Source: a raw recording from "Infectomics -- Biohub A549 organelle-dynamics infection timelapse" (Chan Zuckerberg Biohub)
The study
Live A549 human lung adenocarcinoma cells carrying fluorescent reporters were imaged in 3D over time on Mantis, a correlative label-free and light-sheet microscope, under three conditions: uninfected (well B2), dengue virus at MOI 5 (B3) and Zika virus at MOI 5 (B4), 81 fields each.

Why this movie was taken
It is one of the fields from dengue well B3, part of a systematic collection and not chosen for what it shows. Left panel: fluorescence, green = CAAX-mScarlet (plasma membrane), magenta = H2B-IFP (nucleus). Right panel: label-free phase of the same field, one plane. There are 11 frames, 120 min apart, from 5 h to 25 h after infection (taking the archive's 'hours post perturbation' as the first frame); 0.260 µm per pixel. No channel reports which cells are infected. The fluorescence is a projection that may not span the cells' whole depth, reduced in size and shown with gamma 0.7 and fixed contrast; the brightest parts can saturate. Bleaching, drift and focus were not corrected. Fields of one well can overlap, so they are not independent replicates.

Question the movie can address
What, if anything, changes in the shape, membrane, nuclei, position or number of cells in this dengue-virus well over the recording, and how does it compare with uninfected fields?

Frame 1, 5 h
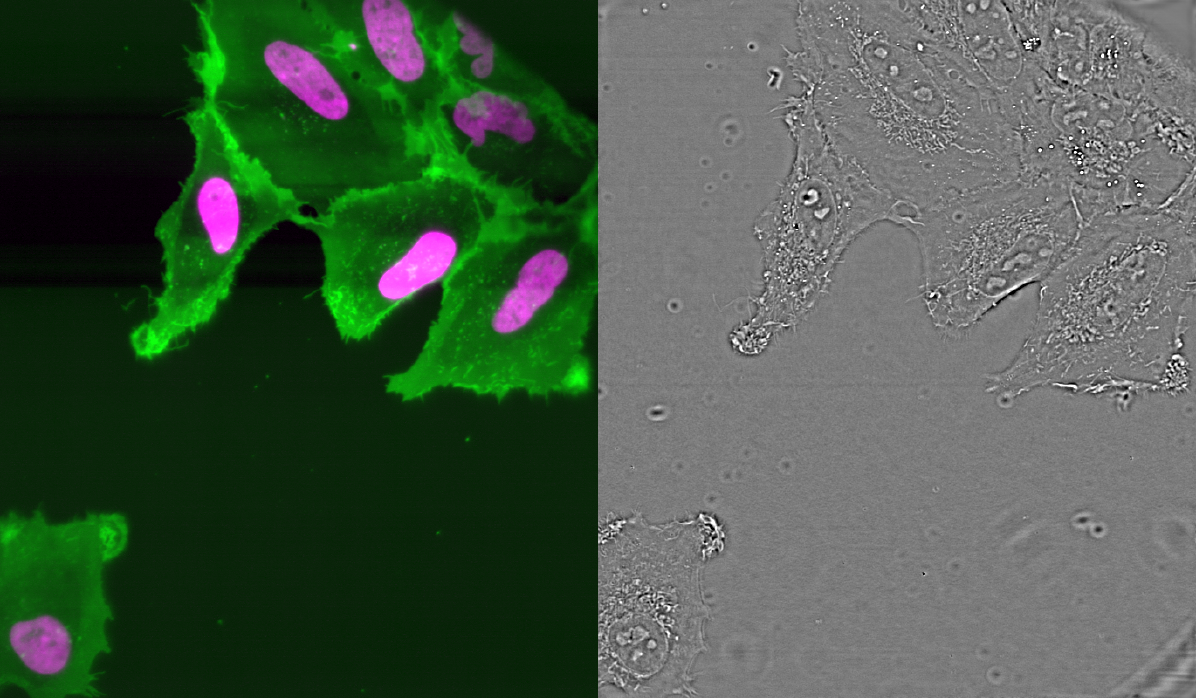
A549 cells, a human lung tumour line with epithelial character, here form the loose edge of a cell patch facing bare substrate, with one separate cell across the gap. CAAX-mScarlet is held in the inner plasma membrane by a lipid tail and outlines edges, protrusions and some internal vesicles; H2B-IFP marks chromatin. Dengue virus is known to enter by endocytosis and copy its RNA on remodelled ER membranes in the cytoplasm, usually releasing new virions only from about half a day on. The experiment asks whether this hidden replication eventually alters cell shape, adhesion, division or survival.

At 5 h the cells look alive and attached. They are spread flat, bristle with fine filopodia or retraction fibres, and touch along membrane-rich, probably overlapping borders. The spindle-shaped cell at the patch edge ends in a ruffled tip and joins its neighbour by a narrow bridge. Most nuclei are smooth interphase ovals, and phase shows nucleoli and granular organelles around them. One nucleus deeper in the patch is lobed, which tumour cells often show without infection. No cell is rounded, blebbing or in mitosis. Infection status is unknown for every cell, so this is a baseline, and any dengue effect needs comparison with uninfected fields.

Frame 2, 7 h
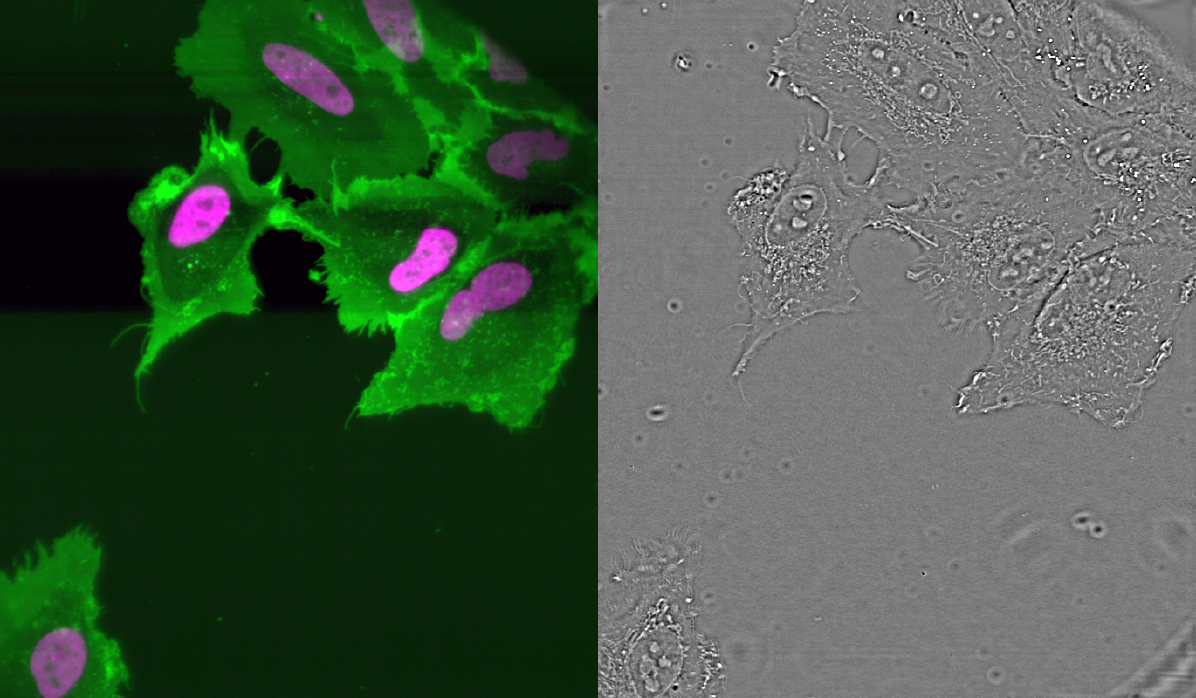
The cells are remodelling their edges and contacts while staying attached, which is ordinary motile behaviour for A549 cells next to open space. The former spindle cell has changed polarity. Its ruffled tip has narrowed to a thin tail, probably a retracting one, while a new ruffle has formed on its flank beside the nucleus and the body has broadened. It has partly peeled away from the large cell above, opening gaps spanned by membrane strands, yet it keeps its bridge to the next cell. That large cell has extended a flat sheet over free substrate, probably driven by actin. The two cells at the lower patch edge have closed the cleft between them, and the nucleus of the outer one is now pinched in the middle, perhaps squeezed by cytoskeletal forces. The separate cell has swapped its corner ruffle for a spiky fringe.

No cell has divided, rounded up or died. Nothing here points specifically to dengue, and matched uninfected fields are needed to judge these rates.

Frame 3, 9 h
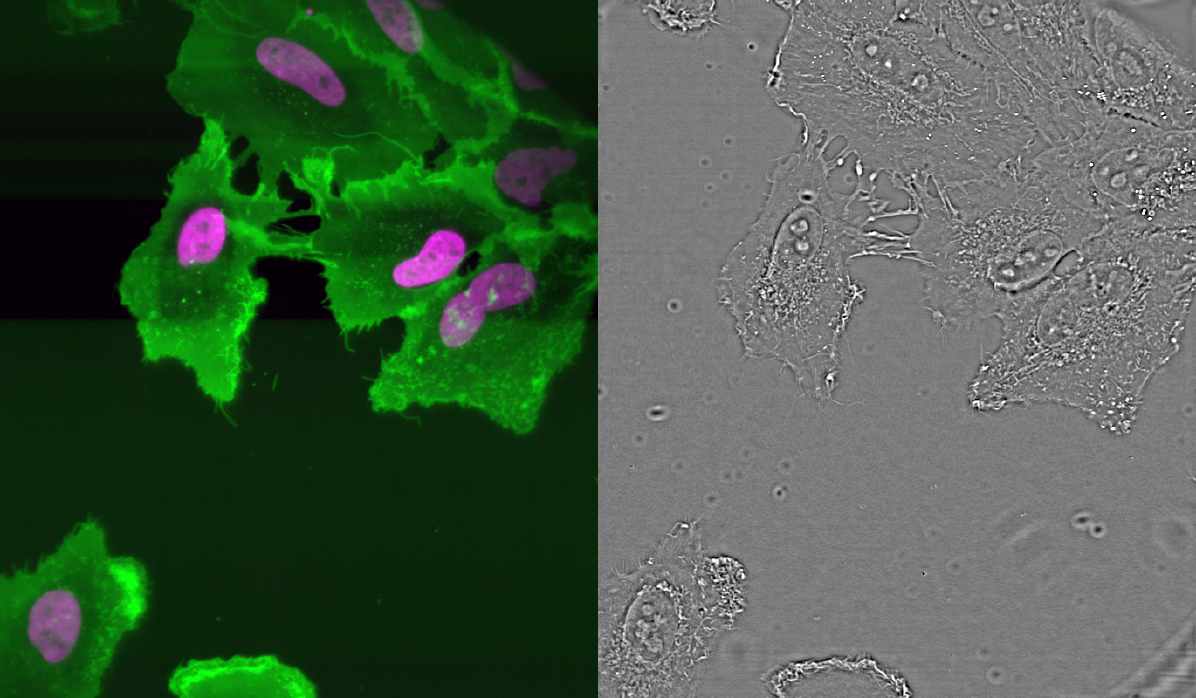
The cells keep migrating and renegotiating contacts. The former spindle cell has absorbed its thin tail, supporting retraction, and replaced it with a broad flat sheet; its flank ruffle has vanished, so that was transient. Its bridge to the next cell has frayed into several taut strands, probably retraction fibres left where adhesions hold as the bodies separate. The two lower cells remain in contact, but the seam has reopened slightly beside the nuclei, so the earlier closure was not stable.

The pinched nucleus persists, now with patchy CAAX-mScarlet signal over it, perhaps overlying vesicles or membrane folds; a projection cannot place them inside the nucleus. The separate cell has moved its nucleus toward the patch and grown a large ruffle facing the gap. Two more cells are entering at the field margins, one led by a broad ruffled edge. Debris on the substrate has stayed put, so these cells moved in rather than the stage shifting.

Division and death remain absent, and this motility gives no dengue-specific sign.

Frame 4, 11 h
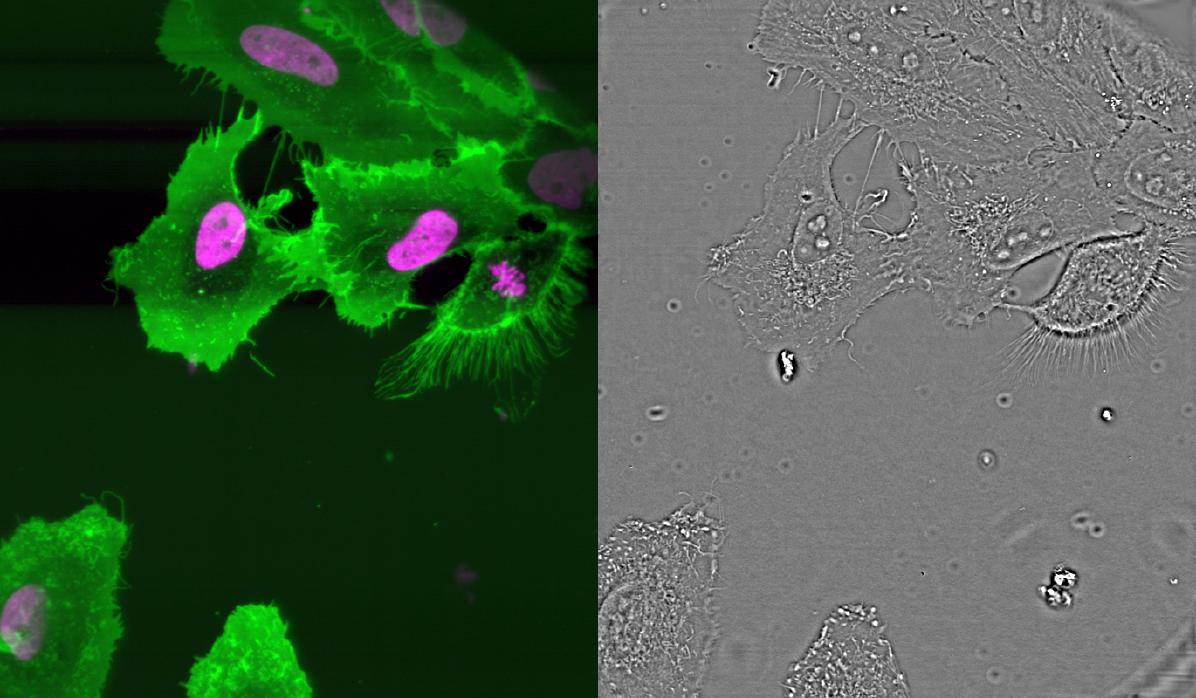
The outer lower cell, whose nucleus was pinched, has entered mitosis. Its chromatin is now a compact, irregular cluster with chromosome arms jutting out, probably prometaphase. The body has drawn in and begun to round, opening a gap beside its neighbour, while a fan of CAAX-mScarlet-rich retraction fibres still reaches toward its former edge. In other cultured cells, such fibres keep rounding cells anchored and help orient the spindle and respreading. The earlier pinch therefore did not prevent mitotic entry, though completion remains unseen.

The former spindle cell has replaced its taut strands to the next cell with a broad membrane contact, but is now joined to the large cell above mostly by thin tethers. The separate cell has lost its gap-facing ruffle and its nucleus has moved back.

New refractile fragments, some with faint H2B-IFP signal, may be remains of cells that died elsewhere. The mitotic cell's infection status is unknown, so its division neither shows nor excludes a dengue effect.

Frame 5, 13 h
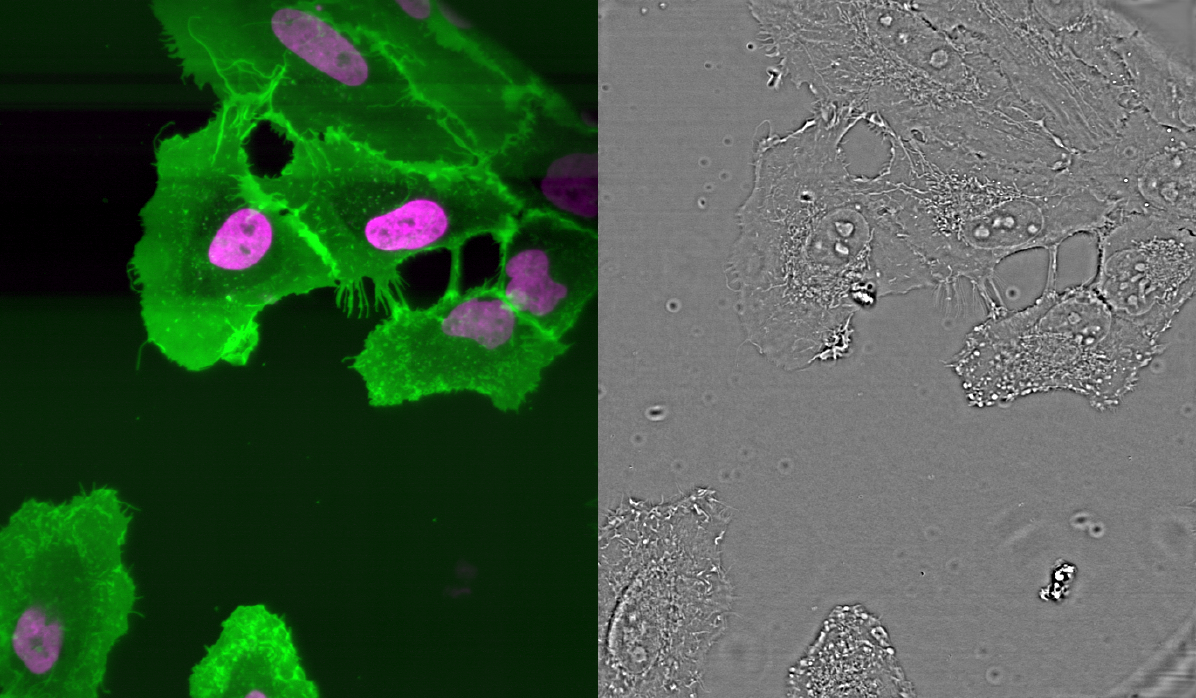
The rounding cell has probably completed division. Two interphase nuclei with smooth outlines now occupy the place of the condensed chromosomes, and a CAAX-mScarlet-rich border separates two bodies, so chromosome separation, cytokinesis and nuclear reassembly probably all happened within this two-hour gap. Nucleoli are visible again in phase. The outer daughter has spread over substrate the retraction fibres had spanned, as if respreading along them; those fibres are gone. Both nuclei are irregular and one is lobed, which can follow mitotic exit, and no micronucleus is evident. Strands still tie the pair to the neighbour above across widening gaps.

The former spindle cell has turned its broad contact with that neighbour into a straight, membrane-rich seam, and has rebuilt overlap with the large cell above, shrinking the hole between them. It has also raised a new ruffle beside refractile fragments, perhaps handling debris.

This cell could therefore divide by 13 h, but its unknown infection status leaves dengue's effect unresolved. No resident cell has visibly died.

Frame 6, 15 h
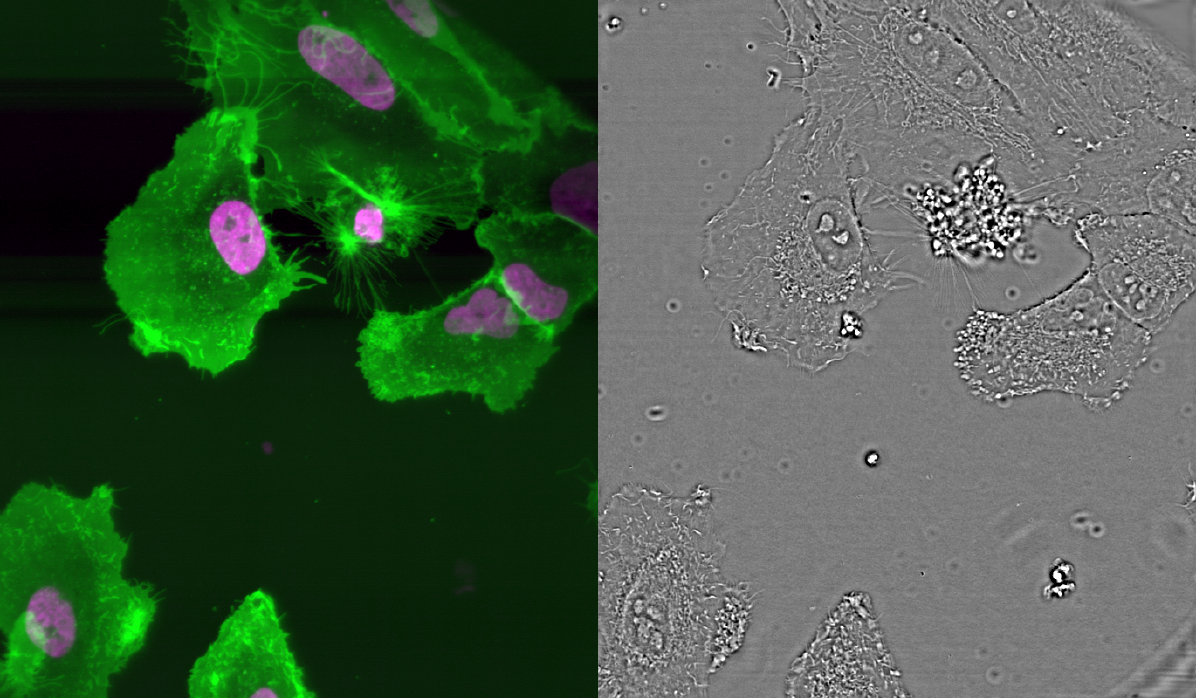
The cell between the former spindle cell and the recent daughters has collapsed and is probably dying by apoptosis, the first likely death of a resident cell here. Its large oval nucleus has shrunk to a compact, lobed, bright H2B-IFP mass, and phase shows its body as a refractile cluster of blebs. Mitotic rounding also leaves such radiating retraction fibres and compact chromatin, but the extensive blebbing argues against it. The collapse fell within one two-hour gap, so its order is unseen. Caspase-driven actomyosin contraction is the usual cause, though nothing here reports caspases.

The neighbours have lost their seam and strands to it. The former spindle cell now has a free, spiky edge there, while the large cell above has spread into part of the vacated area. The daughters remain spread and in contact, the outer with a bilobed nucleus.

Dengue can kill A549 cells, usually later, but spontaneous death or imaging stress could explain one event; uninfected death rates are needed.

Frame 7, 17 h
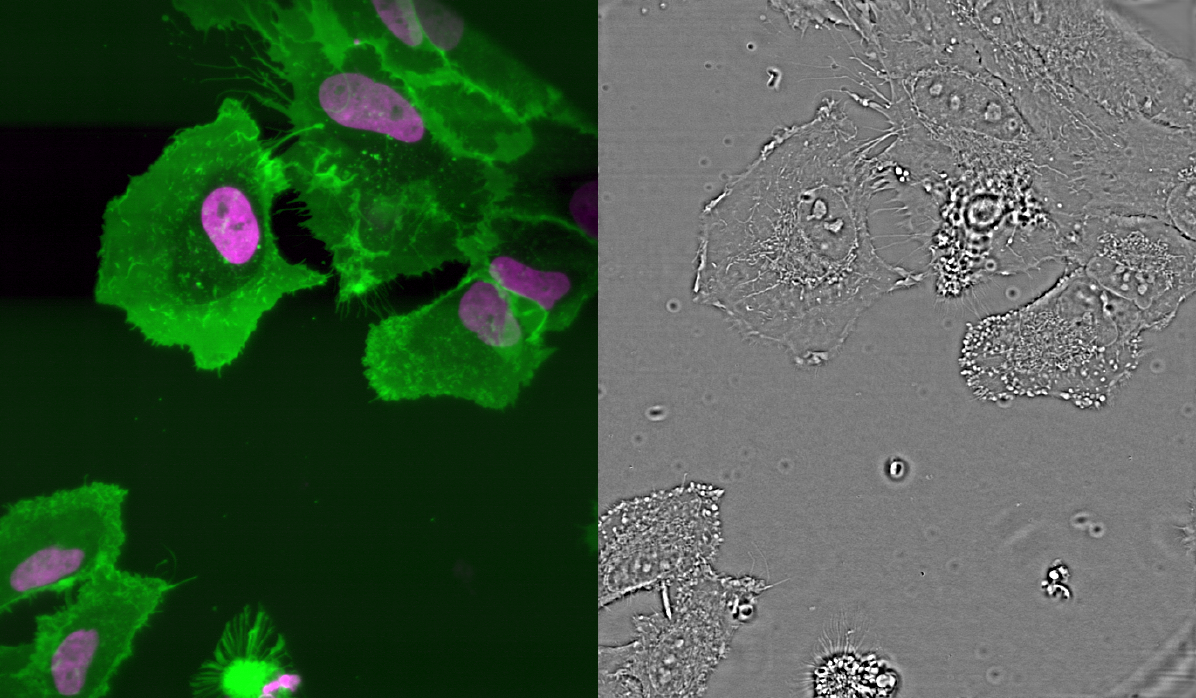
A second cell has probably begun to die. The cell at the lower margin, spread and pointed at 15 h, is now a compact, CAAX-mScarlet-bright body anchored by retraction fibres. Its H2B-IFP is clumped to one side and phase shows dense blebs. The field edge cuts it off, so mitotic rounding is not excluded.

The first collapsed cell has lost its bright chromatin. A faint H2B-IFP haze lies over a large round body among the refractile blebs, so that body is probably the corpse's core rather than an empty vacuole. No daughter nuclei have appeared, which favours death over mitosis. The large cell is moving into the site: its nucleus has shifted about 12 µm, mostly toward it, and a ruffled membrane sheet, probably its own, covers the ground beneath or around the corpse, perhaps to engulf it. The missing chromatin may have degraded or risen beyond the imaged depth.

Two cells with similar nuclei now occupy roughly the separate cell's place. Together they carry about 1.5 times its earlier H2B-IFP signal, whereas the cell that divided by 13 h roughly kept its total, so a neighbour moving in is likelier than an unseen division. The earlier daughter's bilobed nucleus is smooth again, so that distortion was reversible.

Two likely deaths alongside healthy-looking neighbours fit dengue injury, but also background loss.

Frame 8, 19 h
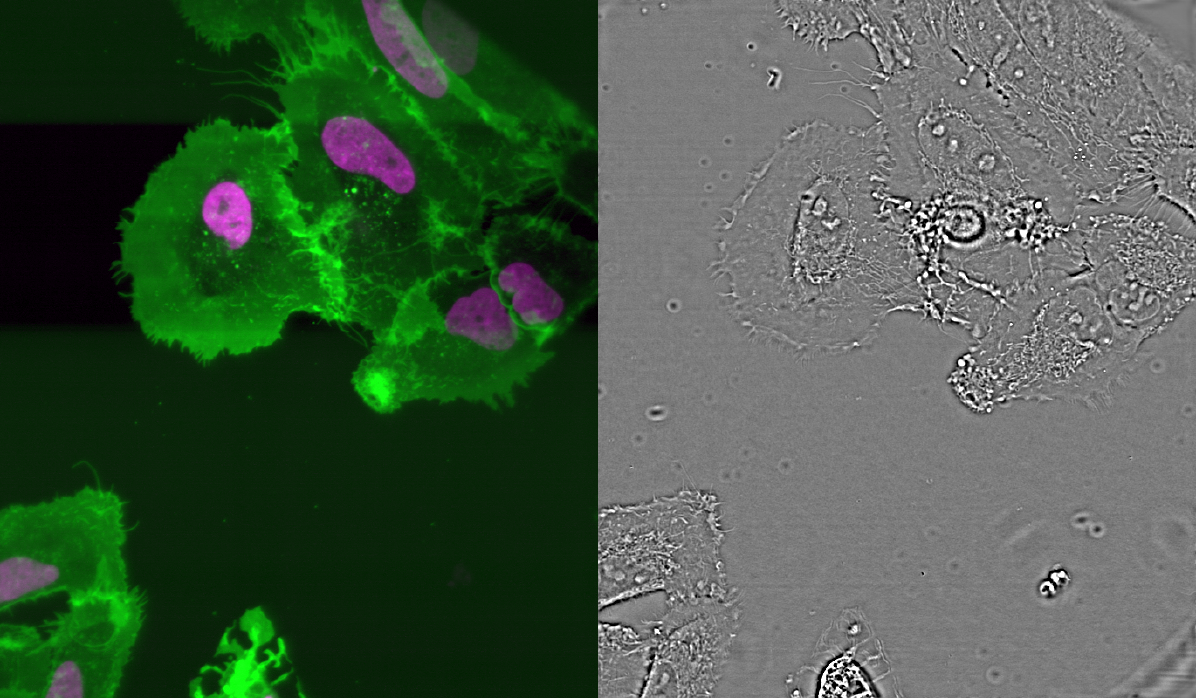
The surviving cells are closing the space left by the first dead cell. The large cell's nucleus has moved about 12 µm further toward the site, so the whole cell is relocating rather than only extending a sheet. It now meets the former spindle cell along a wide, ruffled CAAX-mScarlet-rich seam where a gap lay at 17 h, and has closed most of the gap to the outer daughter. The corpse persists in phase, its blebs now in two clusters flanking the round body, which still carries a faint H2B-IFP haze. CAAX-mScarlet vesicles lie between that body and the large cell's nucleus, but ordinary endosomes could explain them, so engulfment remains a guess.

The former spindle cell has lost its corners and spread into a smoother, spiky-edged fan. Its nucleus is about a quarter smaller in projection and indented yet keeps nucleoli, so shape change is likelier than condensation. The outer daughter has gathered its leading edge into a ruffled knob.

The lower-margin cell, called probably dying at 17 h, is now less certain: its blebs are less prominent and it has a pointed, thin fringe, but its chromatin is out of view. Deeper in the patch, a neighbour has pulled back, trailing retraction fibres. No new death is clear, and dengue's role stays unresolved.

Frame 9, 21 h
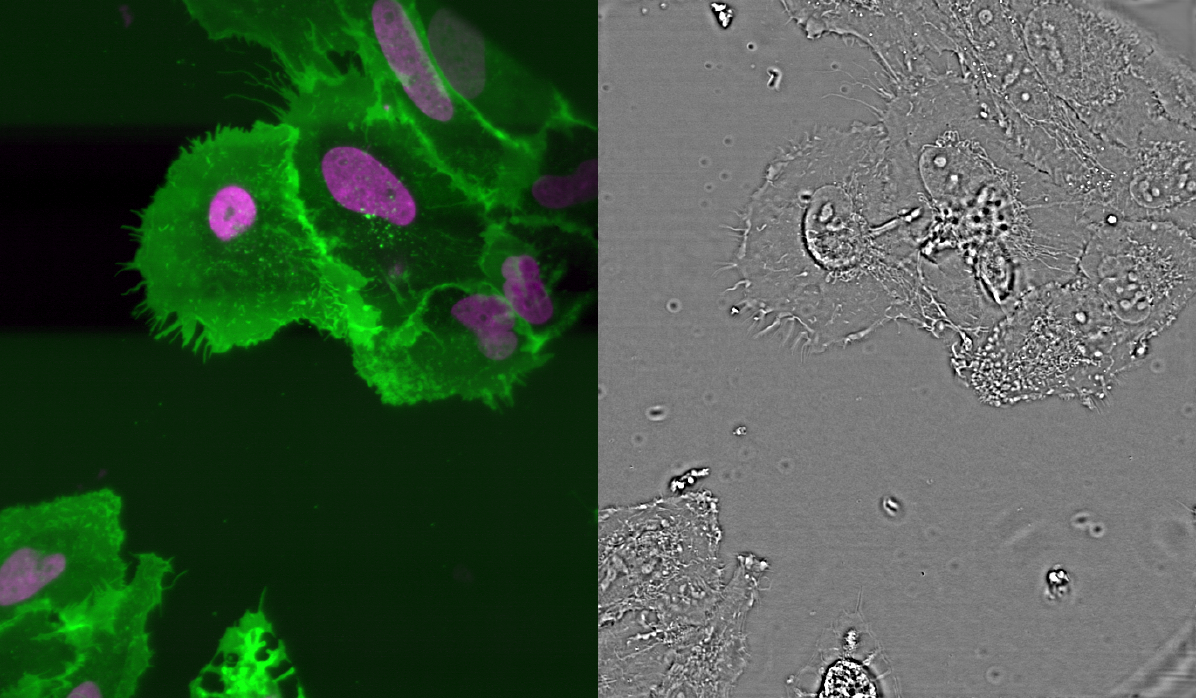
The surviving cells are sealing the patch. The former spindle cell and the large cell have tightened their broad ruffled seam into a narrower, straighter border, folded into a membrane-rich flap at its end near the outer daughter. The large cell's nucleus now lies about 10 µm from where the dying cell's nucleus was, so it has largely taken over that place. The outer daughter has spread its ruffled knob into a broad, textured front, so that knob was transient, and its nucleus is lobed again. The neighbour that had pulled back has probably respread, as a nucleus and body now occupy its gap.

The first corpse's round body is gone, leaving a compact vesicle cluster and an elongated remnant. A compact H2B-IFP speck, brighter than the earlier haze, lies directly over that remnant, so it probably holds the last of the dead cell's chromatin. The remnant sits within the large cell's outline, which would fit engulfment, but a corpse resting on top would project the same way.

The former spindle cell's nucleus has shrunk and rounded further, with a strong phase rim. It keeps its nucleolus and the cell stays spread, so it may be thickening rather than dying. The lower-margin cell remains compact, granular and riddled with membrane-lined holes, which again favours injury. No new death or mitosis is clear, and dengue's role stays unresolved.

